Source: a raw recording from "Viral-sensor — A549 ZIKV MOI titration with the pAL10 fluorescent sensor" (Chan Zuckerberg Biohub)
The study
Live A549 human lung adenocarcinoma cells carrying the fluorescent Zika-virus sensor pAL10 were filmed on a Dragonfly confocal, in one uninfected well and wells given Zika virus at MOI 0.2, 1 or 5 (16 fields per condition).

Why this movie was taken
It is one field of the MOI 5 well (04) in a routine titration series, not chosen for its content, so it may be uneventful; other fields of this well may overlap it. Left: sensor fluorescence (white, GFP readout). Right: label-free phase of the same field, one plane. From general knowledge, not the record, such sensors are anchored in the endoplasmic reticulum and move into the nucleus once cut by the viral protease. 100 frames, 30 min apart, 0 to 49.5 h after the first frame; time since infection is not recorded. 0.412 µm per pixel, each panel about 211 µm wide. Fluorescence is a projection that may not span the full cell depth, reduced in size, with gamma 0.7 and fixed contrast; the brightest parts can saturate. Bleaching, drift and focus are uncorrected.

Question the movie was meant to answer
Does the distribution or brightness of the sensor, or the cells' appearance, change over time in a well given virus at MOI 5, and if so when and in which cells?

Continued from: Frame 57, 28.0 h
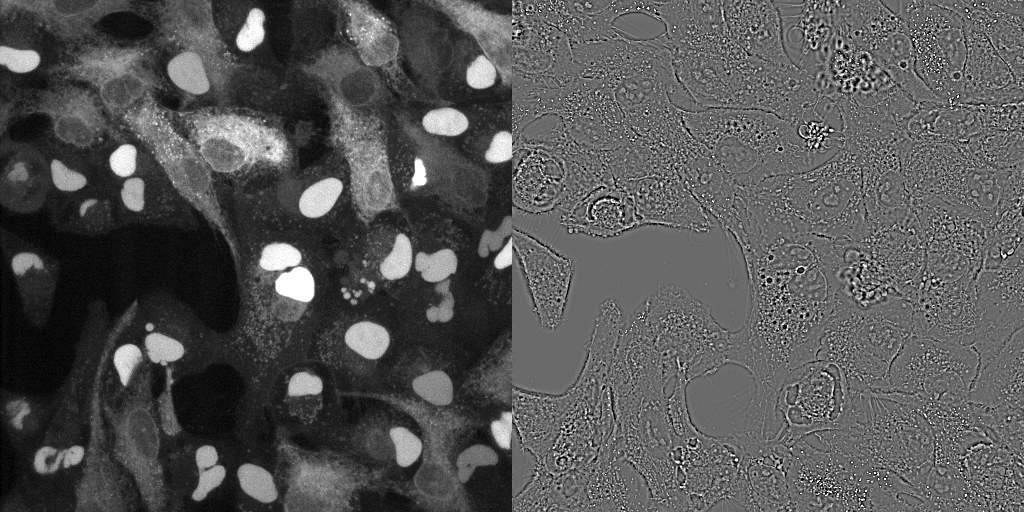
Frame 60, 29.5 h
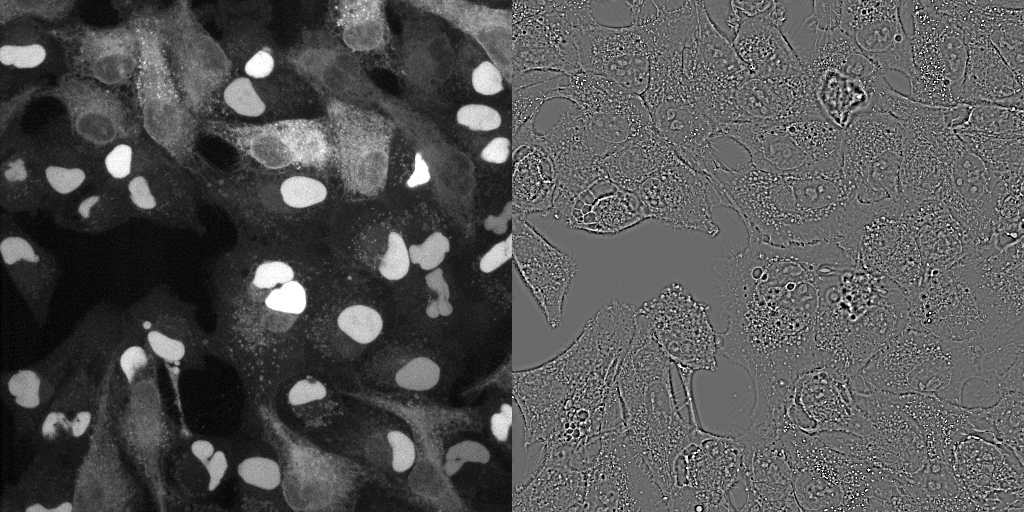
Dying cells finish collapsing while most cleaved cells and the uncut holdouts carry on. The central apoptotic cell loses most of its GFP-filled bodies by 28.5 h and nearly all by 29.5 h, yet a blebbed remnant stays in phase. GFP may have leaked through failing membranes, though fragments could also have left the imaged depth. The upper-edge dying cell draws its loose blebs into a compact, refractile corpse by 29.0 h.

The intense angular nucleus at the right re-expands, from about 50 µm² at 28.0 h to 75 µm² at 29.5 h, which argues against progressive pyknosis. A cleaved cell below the gap contracts from a thin sheet into a dense, granular body by 28.5-29.0 h while keeping an intact oval nucleus; without sustained blebbing, this could be simple retraction.

The perinuclear bodies keep remodelling: the lower one's sharp boundary loosens by 29.5 h as its nuclear cap lengthens. In the lower-left sheet, a two-part nucleus curls around a GFP-free hole where phase shows a cluster of round vesicles, so vacuoles as well as ER can mould these nuclei.

The elongated uncut cell withdraws its long tail, and the vesicle-bearing cell meets its right-hand neighbour. Their nuclei stay rimmed without lasting filling, so cleavage has not spread to them.

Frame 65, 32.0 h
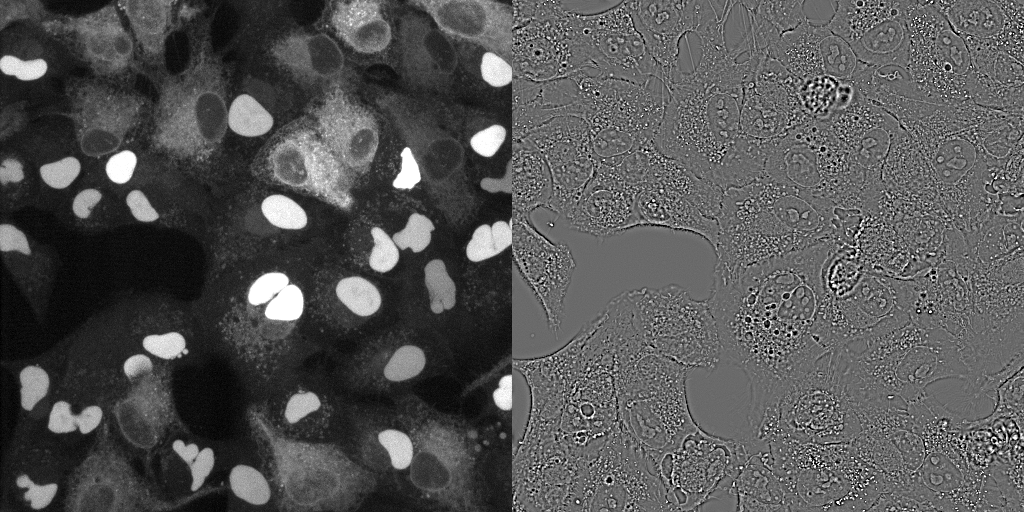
Another cleaved cell dies while other contracted cells recover. In the lower-right sheet, its already dimmer nucleus becomes irregular at 30.0 h, is barely visible at 30.5 h, and by 31.0 h the cell is a cluster of blebs with only faint GFP-filled spheres. This fits apoptosis, with GFP probably leaking as membranes fail. The contracted cell below the gap respreads by 30.0-30.5 h, confirming simple retraction. The left-edge cell flattens by 32.0 h with one lobed, GFP-filled nucleus in view, as expected if it left mitosis without dividing, though a hidden sister remains possible. The angular nucleus widens to more than twice its 28.0 h area, so it was not collapsing for good.

The reunited sisters of the lower vesicle-bearing line now look like one cell with two intense nuclear profiles in a shared granular zone; they may have fused or may only be pressed together. The round, sensor-excluding vesicles around these nuclei resemble those their mother carried before its sensor was cut. They are therefore probably inherited droplets or endocytic vacuoles rather than virus-induced ER vacuoles. In the left cluster, the sharp perinuclear ring fades by 31.5 h.

The vesicle-bearing cell and its neighbour slide alongside each other, keeping dark, rimmed nuclei and intact ER, so close contact with positive cells has not led to visible cleavage.

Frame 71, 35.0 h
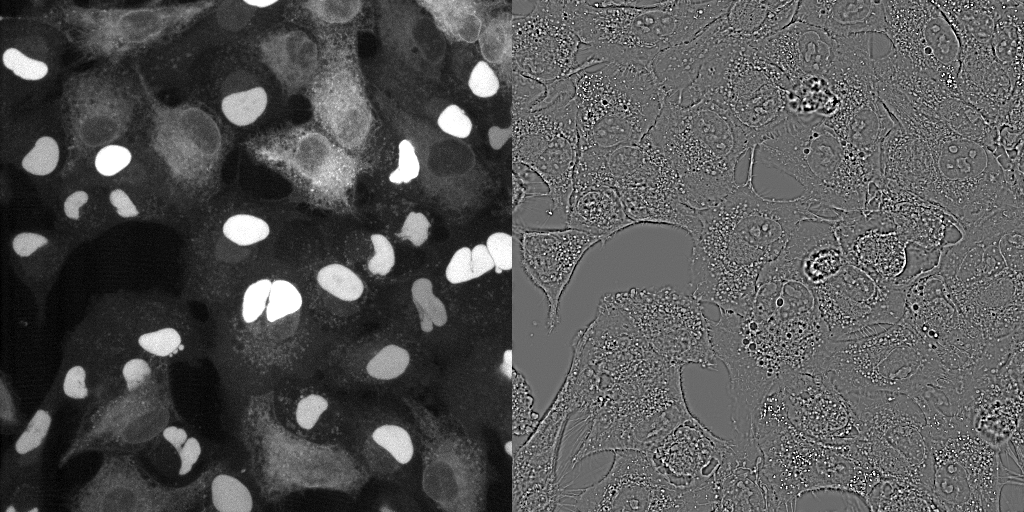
The system now divides into stable cleaved cells, dead remnants and motile cells whose sensor stays intact. The bright vesicle-bearing cell and its neighbour have hazier nuclei at 32.5-33.0 h, but dark, rimmed ones again at 33.5 h, so this still looks like focus rather than protease activity. The vesicle-bearing cell pushes a pointed arm outward from 33.5 h while a gap opens beside it, probably because crawling cells are pulling contacts apart. At the upper-right corner, an uncut cell rounds around an irregular sensor-poor patch at 33.0-33.5 h; two rimmed nuclei lie there by 35.0 h, so it probably divided, though the frame edge cuts it off.

Beside the central corpse, a cleaved cell with a crescent nucleus gains a sharp, granular outline by 34.5-35.0 h, and its lobed neighbour's nucleus becomes smaller and spikier. Contraction or early death could explain both; neither is blebbing clearly. The lower-right corpse loses its faint GFP spheres by 32.5 h, consistent with leakage.

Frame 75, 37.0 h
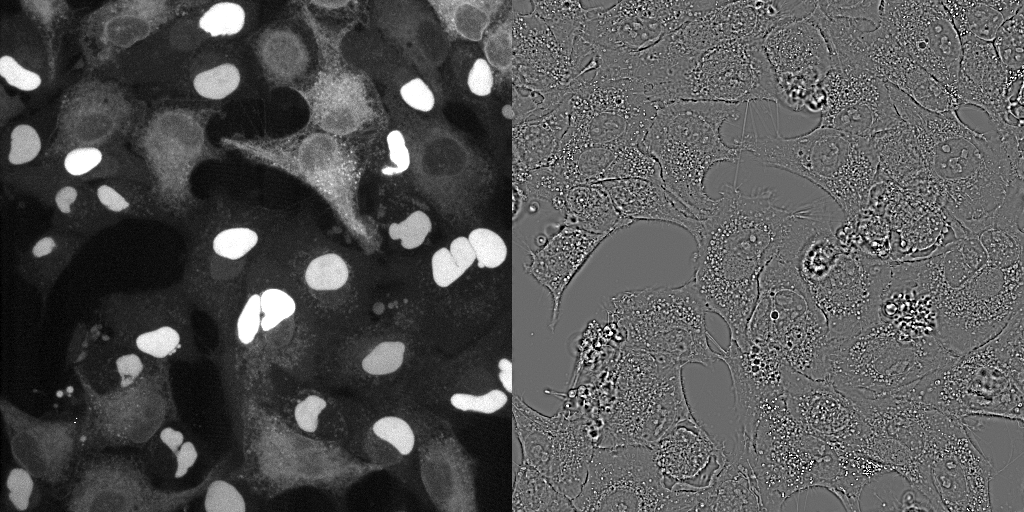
Death now claims three more cleaved cells in quick succession, each leaving ruptured or fragmented GFP. The cell at the right with the dim, lobed nucleus goes first: its nucleus compacts at 35.5 h as the surface blebs, and by 36.0 h only small GFP-filled spheres remain. In the lower-left sheet, nuclear GFP spills into the surrounding cytoplasm at 35.5 h, before blebbing is strong at 36.0 h, so there the nuclear barrier probably fails early. The cell with the crescent nucleus beside the central corpse stays intact through 36.0 h, breaks into pieces at 36.5 h and has nearly lost its GFP by 37.0 h, settling its sharp outline as early death. All three fit apoptosis, perhaps virus-induced.

The spiky-nucleus neighbour shrinks at 36.0 h but re-expands, so its death is not supported. A small nucleus beside the left gap shrinks by 37.0 h and remains unresolved.

The uncut vesicle-bearing cell stretches one arm across the widening gap and another to the newly dead cell, its nucleus still rimmed.

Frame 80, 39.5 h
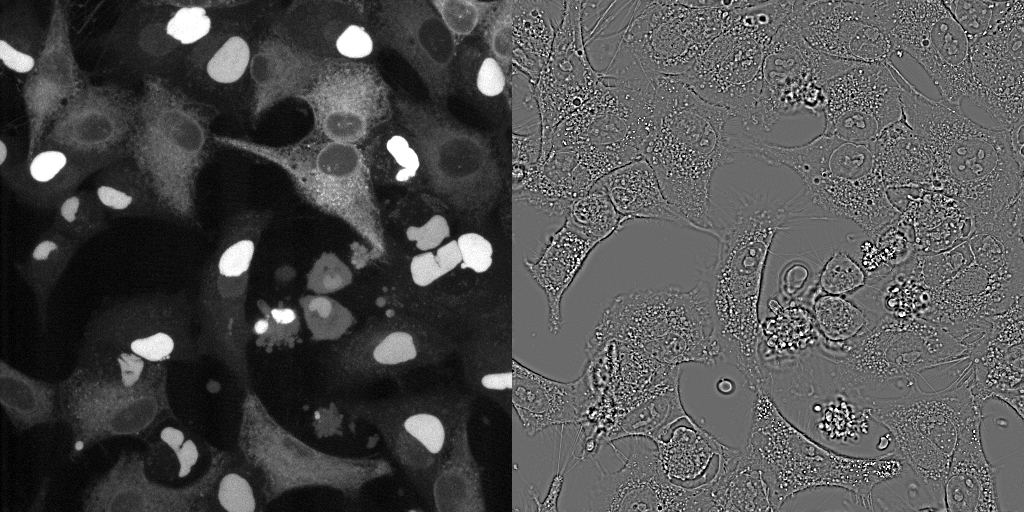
Division and death now occur side by side among cleaved cells. The cell beside the central corpse enters mitosis. Its nuclear GFP begins spreading into the cytoplasm at 37.5 h while the cell is still flat, so the nuclear barrier opens before rounding. It then retracts on fibres, rounds smoothly by 38.5 h, and by 39.5 h has become two compact cells with brighter patches inside, probably re-forming nuclei. Early GFP spillage alone therefore does not indicate death.

By contrast, the cell with a notched nucleus below shrinks by 38.0 h and blebs at 38.5 h as its GFP largely disappears. The reunited, vesicle-bearing sisters in the centre keep both intense nuclear profiles until 39.0 h, then collapse together within half an hour into a single blebbing mass around small, intense condensed bodies. Both events fit apoptosis. Collapse as one body favours a shared, possibly fused cytoplasm, though two touching cells could die together; their vesicles resemble those present before cleavage, so these are weak evidence for a cause.

The small nucleus beside the left gap persists, so its death is not supported. The vesicle-bearing cell and its neighbour alternate between hazy and dark nuclei but stay rimmed and uncut.

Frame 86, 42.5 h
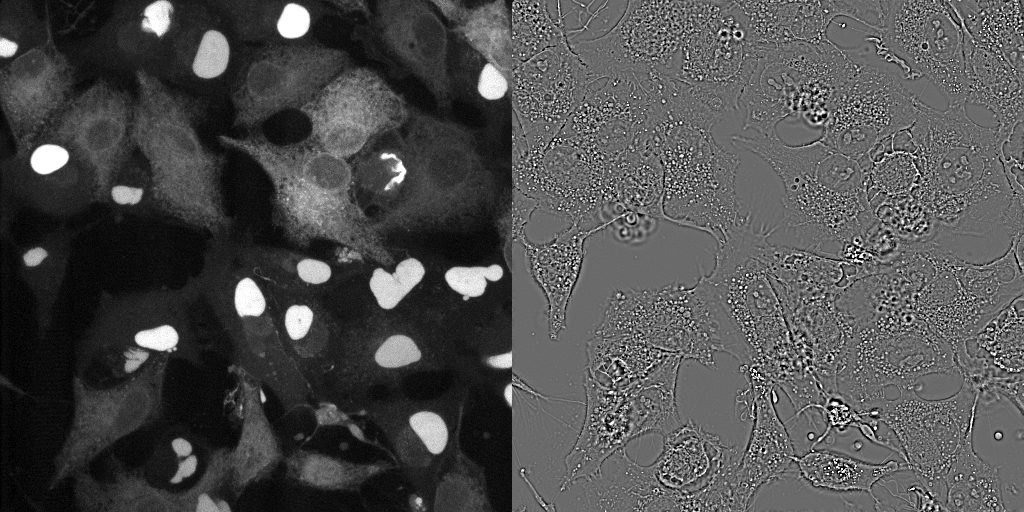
The central mitosis completes while other cleaved cells keep dying. Its two daughters are still hazy with free GFP at 40.0 h, but their nuclei are already filled ovals, and their cytoplasm is dim by 41.5 h, so re-import again takes roughly an hour or so.

Nearby, the dimmer lobed nucleus on the right breaks into GFP-filled blebs at 41.0 h and has vanished by 41.5 h. One of the paired small-nucleus cells by the left gap likewise becomes blebs by 40.5 h; both fit apoptosis.

In the lower-left sheet, a cell survives losing GFP from its nucleus. Its cytoplasmic signal doubles at 41.0 h as nuclear brightness dips, then both return to their starting levels by 42.5 h while the cell stays flat. A transient rupture of the nuclear envelope, resealed and followed by re-import, fits best; in other cells such ruptures usually reseal within 10-15 min (PMC13761373).

The intense angular nucleus appears as a ragged crescent at 41.0 and 42.5 h but is thick at 42.0 h, so much of the change is the optical plane cutting a curved nucleus. It bends around a hazy body ringed in phase, without blebbing, so compression by remodelled ER or a vacuole fits better than pyknosis.

Low in the field, an uncut cell retracts and becomes two compact bodies at 42.0 h that respread by 42.5 h, probably daughters. The vesicle-bearing pair flickers but stays rimmed and uncut.

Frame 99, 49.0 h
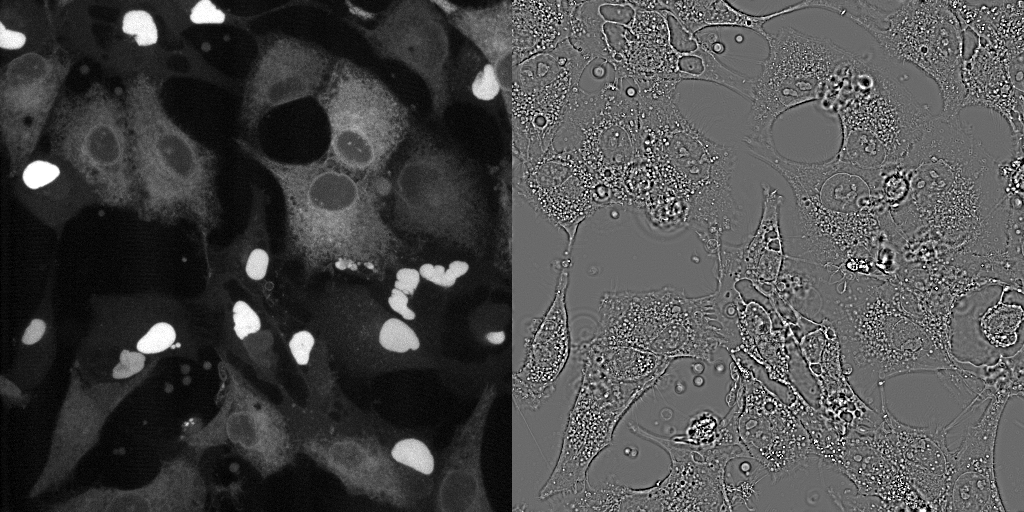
Cleaved cells keep dying while the uncut cells stay intact. The intense nucleus beside the vesicle-bearing pair thickens from its ragged 42.5 h shape and persists to 46.0 h, so that raggedness was not terminal chromatin collapse. By 47.0 h its GFP has spread through a rounding cell body, and by 48.0 h only a faint remnant is left, so the nuclear barrier failed, then probably the plasma membrane. The low cell with a two-part nucleus is blebs by 46.0 h, and the small nucleus by the left gap is gone by 47.0 h. Both fit apoptosis.

Two neighbouring right-hand nuclei become chains of lobes by 49.0 h without blebbing or losing GFP, so this is severe deformation, perhaps from remodelled ER or cytoskeletal force. Adjacent central cells contract into sharp-edged shapes yet keep filled nuclei.

The low-field pair respreads with dark, rimmed nuclei, supporting division of an uncut cell. The vesicle-bearing pair and upper-left cells also remain rimmed, so they may be uninfected or have too little protease.

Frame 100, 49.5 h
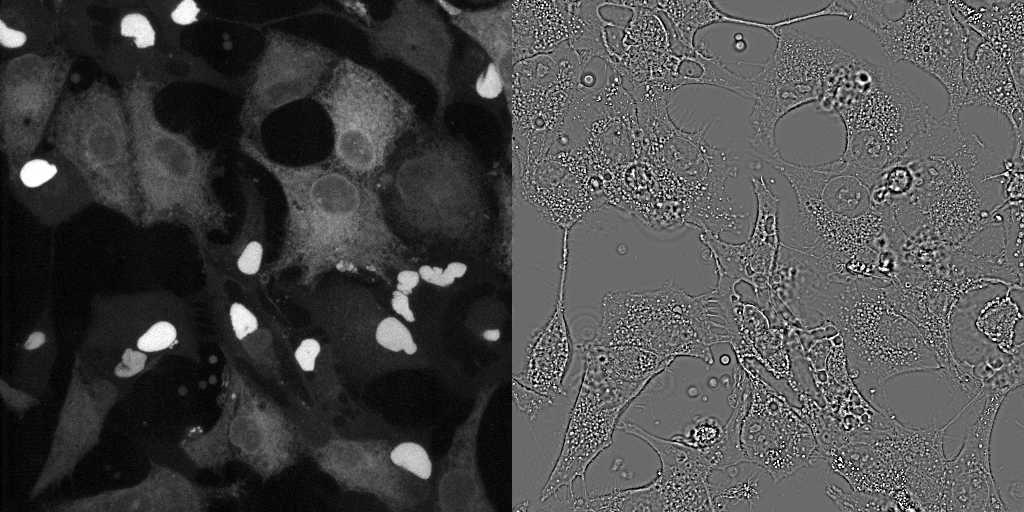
The system ends divided: cleaved cells hold GFP in increasingly deformed nuclei, while the holdouts keep their sensor on the ER. The vesicle-bearing pair, the upper-left cells and the low-field cells all show hazier nuclei at 49.5 h, but rims persist and the shift is shared, so it looks like focus rather than late cleavage.

The two right-hand nuclei remain chains of lobes without spilling GFP, and the large nucleus below them develops a more distinct bud. Their envelopes therefore still retain GFP despite the strain, which remodelled ER or cytoskeletal pulling might cause. At the left edge, a cleaved cell shortens into a granular body on a long tether as its nucleus shrinks; retraction is as likely as early death without blebbing.

Overall, cleavage first appeared around 9-10.5 h, spread cell by cell, and preceded the deaths seen in full view from about 27.5 h; one blebbing cell at the frame corner, of unknown cleavage state, came earlier, at 20 h. Three uninfected fields of the same series develop no lasting nuclear filling over these 49.5 h, so viral protease is the likely cause, although neither protease nor virus is labelled.

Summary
These A549 cells carry a sensor that starts on the ER and probably releases nuclear-bound GFP when viral protease cuts it. At 0 h it fills lacy ER around dark, rimmed nuclei, and until about 8.5 h the cells crawl, exchange contacts and divide without lasting change. The first nucleus fills between 9 and 10.5 h while its ER signal fades. Conversion then spreads cell by cell, each switch taking about 1-2 h or more, and many nuclei are filled by 17.5 h. Cleaved cells still divide: freed GFP disperses at mitosis and is reconcentrated in daughter nuclei, usually within one to two hours. One left-edge cell instead seems to leave mitosis undivided with a lobed nucleus. Many cleaved cells develop perinuclear bodies and indented or lobed nuclei. A blebbing cell of unknown state appears at the frame corner at 20 h; from about 27.5 h cleaved cells in full view bleb, fragment and lose GFP, resembling apoptosis, and deaths recur through 48 h. A minority of cells keep their sensor on the ER to 49.5 h, while still crawling and dividing. By then gaps and debris separate these holdouts from surviving cleaved cells.

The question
Yes: both sensor distribution and cell appearance change. Nuclei are dark and rimmed at 0 h; persistent filling begins at 9-10.5 h, is widespread at 17.5 h and dominates by about 22 h. Nuclear signal also intensifies as cytoplasm dims, though saturation limits measurement. Brief shared hazing of uncut nuclei is a focus effect, and uncut neighbours in the same frames rule out a field-wide change as the cause of filling. In three uninfected fields of this series no lasting filling develops over 49.5 h, a second field of the MOI 5 well fills at about the same time, and one MOI 1 field shows only a few filled nuclei. Infection is therefore the likely cause of cleavage. A similar sensor in A549 cells first entered nuclei 8-9.5 h after infection and never in mock-infected cells (PMC5850402). Cell damage comes later, with clear deaths at 28.0, 31.0, 36.0-37.0, 38.5-41.0 and 45.5-48.0 h. In that earlier work cells with nuclear GFP died far more often than their unconverted neighbours, which fits the selective deaths here, but staining for viral protein is still needed to show infection cell by cell.

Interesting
1. Some cells stay uncut beside cleaved neighbours for nearly 50 h, and look relatively more common at 49.5 h than at 26.5 h. They may be uninfected, restrict replication or carry an unresponsive sensor; their own divisions, selective death of cleaved cells or migration could enrich them. Persistence is clear, the cause unknown. Stain the same field for NS3 and double-stranded RNA, and transfect holdouts with protease.

2. Cleaved cells complete mitosis and their daughters become positive again, while daughters of uncut cells stay dark and rimmed. Infection may therefore pass through division without immediate arrest. Division and GFP re-import are well supported; inheritance of active replication is not. Two positive sisters also reunited by 28 h and collapsed as one body at 39.5 h, so fusion deserves a test. Track lineages with chromatin and membrane markers, then stain daughters for viral RNA.

3. Nuclei bend around perinuclear bodies, and two become chains of lobes without spilling GFP. Another cell leaks GFP at 41.0 h, recovers by 42.5 h and survives, so a nuclear envelope can probably rupture and reseal. Remodelled ER, vacuoles or the cytoskeleton may deform nuclei; in A549 cells, Zika replication vesicles cluster on one side of the nucleus inside a microtubule cage (PMC13288479). Deformation is clear, its mechanism uncertain, and it does not reliably predict death. Image lamin, ER and NS3 together, use correlative electron microscopy, and perturb microtubules or actomyosin.

